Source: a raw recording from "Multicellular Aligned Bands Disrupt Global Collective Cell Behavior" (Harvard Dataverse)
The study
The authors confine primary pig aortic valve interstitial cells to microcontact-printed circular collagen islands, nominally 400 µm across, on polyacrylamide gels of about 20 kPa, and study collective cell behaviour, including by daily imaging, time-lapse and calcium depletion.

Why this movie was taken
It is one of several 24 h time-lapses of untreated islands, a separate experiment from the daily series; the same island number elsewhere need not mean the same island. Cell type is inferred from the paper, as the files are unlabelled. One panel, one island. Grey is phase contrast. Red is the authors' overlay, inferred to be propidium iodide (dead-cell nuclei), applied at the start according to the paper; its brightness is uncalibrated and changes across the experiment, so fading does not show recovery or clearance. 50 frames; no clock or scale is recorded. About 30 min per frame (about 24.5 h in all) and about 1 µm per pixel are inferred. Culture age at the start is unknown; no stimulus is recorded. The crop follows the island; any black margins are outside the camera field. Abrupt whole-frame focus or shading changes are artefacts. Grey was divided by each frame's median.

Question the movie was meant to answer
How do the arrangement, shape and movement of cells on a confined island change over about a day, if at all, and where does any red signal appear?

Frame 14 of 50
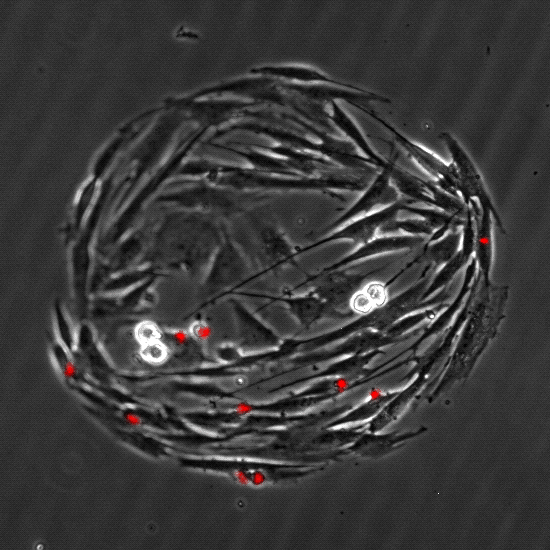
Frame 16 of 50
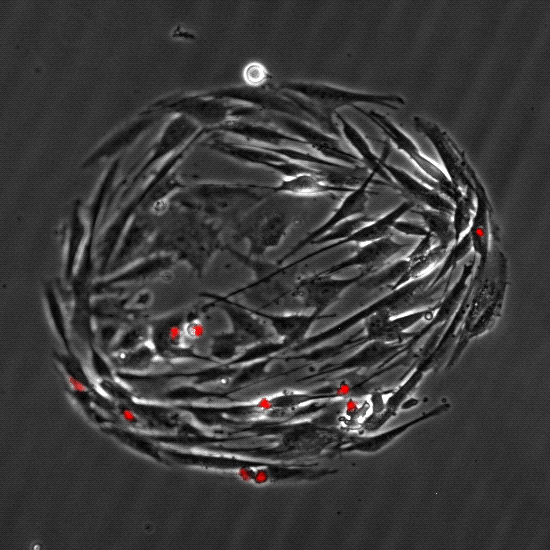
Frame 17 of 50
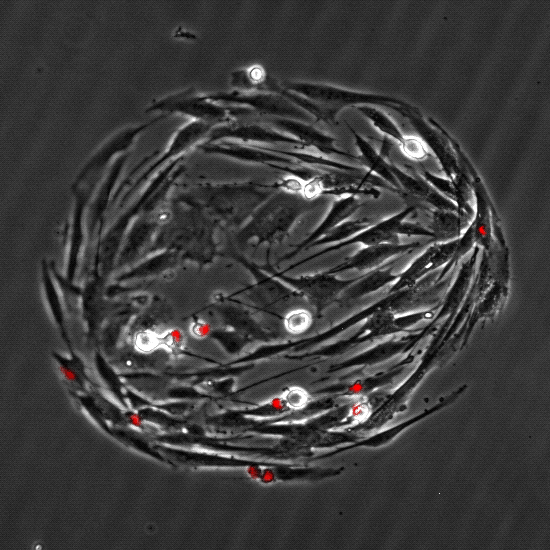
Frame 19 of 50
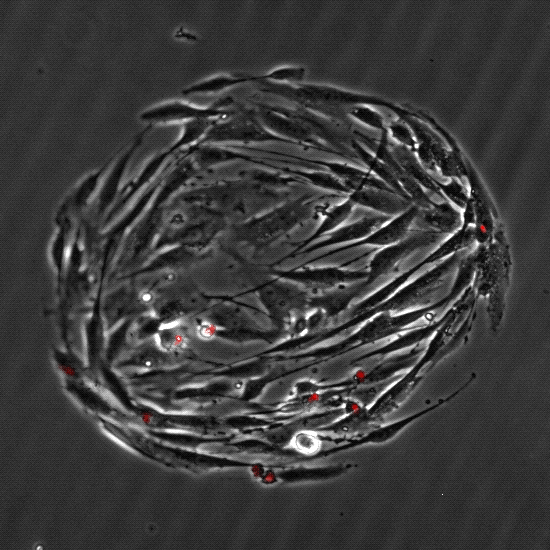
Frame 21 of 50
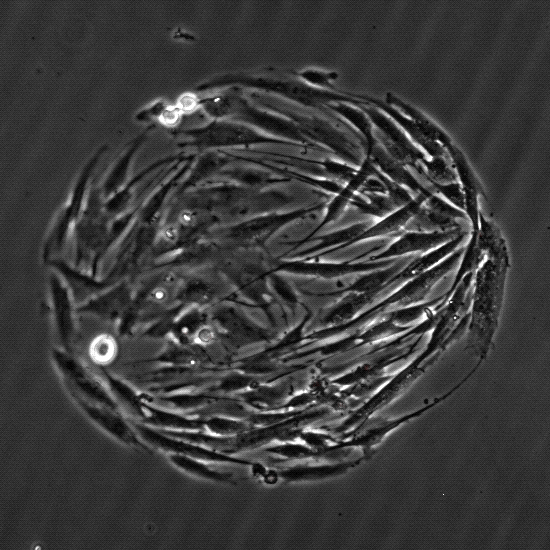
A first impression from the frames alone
Interior order appears to spread leftward from the first convergence, in a few hours in the middle of the movie. Seen: around frames 14-17 spindles fan out from the right convergence while the left interior still holds broad, thin, weakly oriented cells with bare substrate. By frames 23-25 most of the interior is packed spindles arching toward a second convergence on the left, which is clear by frame 28. The change looks concentrated in about frames 19-24 and runs right to left. Inference: the first convergence may act as an organiser whose alignment passes from cell to cell through contact and tension, and the second convergence may be where that order meets the opposite rim. Alternatives are gradual crowding by division, or spindles sliding in from the right.

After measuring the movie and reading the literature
Island interior aligns quickly, no wave detected
On one small round island of valve cells, the poorly ordered middle became aligned within about one to two hours, with no detectable wave travelling from the bundle of cells on the right; a slow wave is ruled out but a fast one is not, and left-side blur helped to create the impression of spreading.

What could not be tested comes first. The movie has no nuclear label, so turning in place, replacement and crowding cannot be separated, and nothing here tests contact or tension. The direction test has limited power: controls show it detects a right-to-left front of 20 px per frame or slower, but not reliably a faster one.

Elongated cells in a disc tend to follow the rim, forcing two points where directions meet; this outcome is established (PMC8767198). The first reader proposed that the right-hand convergence organised this island by passing alignment leftward.

The gain in order is real and brief. Interior order is 0.30-0.34 for 22 frames, then 0.39-0.43. Of 42 patches, 14 show a large step, and 14 of 14 fall in frames 20-24; in three sister islands such steps are fewer and do not cluster. Central focus does not improve at the step, strong common blurring leaves it in place, and neighbouring frames correlate normally. In close-up, broad or short cells give way to long parallel spindles. Display scaling, cropping or averaging is therefore unlikely to have made the step, although spatial averaging makes it look more synchronous than it is: of 23 small tiles that rise, 13 do so in frames 21-25 and 10 do not.

The direction is not supported. Four bins from near to far change at frames 24, 23, 23, 22, opposite to the proposal, with a bootstrapped slope spanning zero. The right fan was ordered from the start, and tissue just beyond it stayed or became less ordered before the step. Left-pole order rises over frames 18-25, together with the interior.

Two measurements lean the reader's way: texture rises earlier on the right, and a sparse pixel map gives a weak positive trend. The left side was defocused from about frame 5 to 24, which can make it seem to organise later. A fast front, about 30 px per frame or more, remains possible.

I prefer a directionless filling-in of a leftover patch, guided by aligned neighbours on several sides. That cause is inferred. Packing changes at the same frame as order, not before, on a proxy confounded with orientation, and rounded bodies are not confined to the preceding hours, so crowding as the trigger is unproven.

The source paper could not be opened; its title makes aligned bands its subject. What is left is the timing of a known kind of ordering on one island of four, of modest interest.

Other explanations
1. Front from the right convergence: for it, earlier texture rise on the right and weak pixel rho +0.24; against, order onsets trend the other way, and 20 px/frame or slower is excluded. The reader's frames 19-24 imply roughly 30 px/frame (160 px in 5 frames, inference), disfavoured but not firmly excluded. About 0.12.
2. Front from the left rim: point estimates favour it (24 to 22) and left-pole order rises from frame 18; interval includes zero. About 0.15.
3. Spindles sliding in from the right: summed axis motion over 8 steps from frame 17 is -13, +2, -20, -7 px in four bands from near to far (negative is rightward), so no net leftward drift; median all-tile drift -6 px was not removed, and after subtracting it the 140-220 px band would be about 8 px leftward. About 0.07.
4. Focus as the source of the order step: central focus does not rise, a heavy common blur keeps change-point 22-24, cells visibly elongate. About 0.05. It does explain part of the left-side impression.
5. Division or death then re-spreading in the middle: compatible, not separable; overlaps with the best explanation.

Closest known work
Nearest opened: PMC8767198, which reviews Duclos et al. 2017: spindle-shaped cells in a disc align with the rim and end with two +1/2 defects, predicted near 0.669R. Same: circular confinement, spindle cells, two poles. Differs: equilibrium theory, no time course; here the poles lie nearer the rim (about 0.83R and 0.97R from hand-placed points, inference).
PMC13594122 (opened): myoblast nematic order increases gradually at confluency, domains expand, comet-shaped defects act as organising centres for stress. Differs: unconfined, myoblasts; no front from one defect in the passages read.
PMC8478414 (opened): rat embryonic fibroblasts on circular patterns, radial alignment at the boundary only; rigid substrate, compact cells.
PMC10372565 (not opened; search abstract): fibroblasts on ridges imposing +1/-1 defects.
The Duclos papers were not opened. Left as new: only the timing of a known ordering on one island.

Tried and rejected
Bare-substrate threshold returned zero in every frame, uninformative. Ridge density as a packing proxy is confounded with orientation. Bins beyond 280 px or before 120 px gave no clear step and were not used for lag. Tile displacement is jitter-limited. Per-pixel onset map too sparse for a speed. Sister kymographs with hand-placed poles are descriptive only; the pole-free patch test replaces them. My earlier reading that all fronts slower than 40 px/frame are excluded was too strong once the controls went through the same bootstrap. Needed but not possible: nuclear tracking, cell counts, a test of contact or tension.

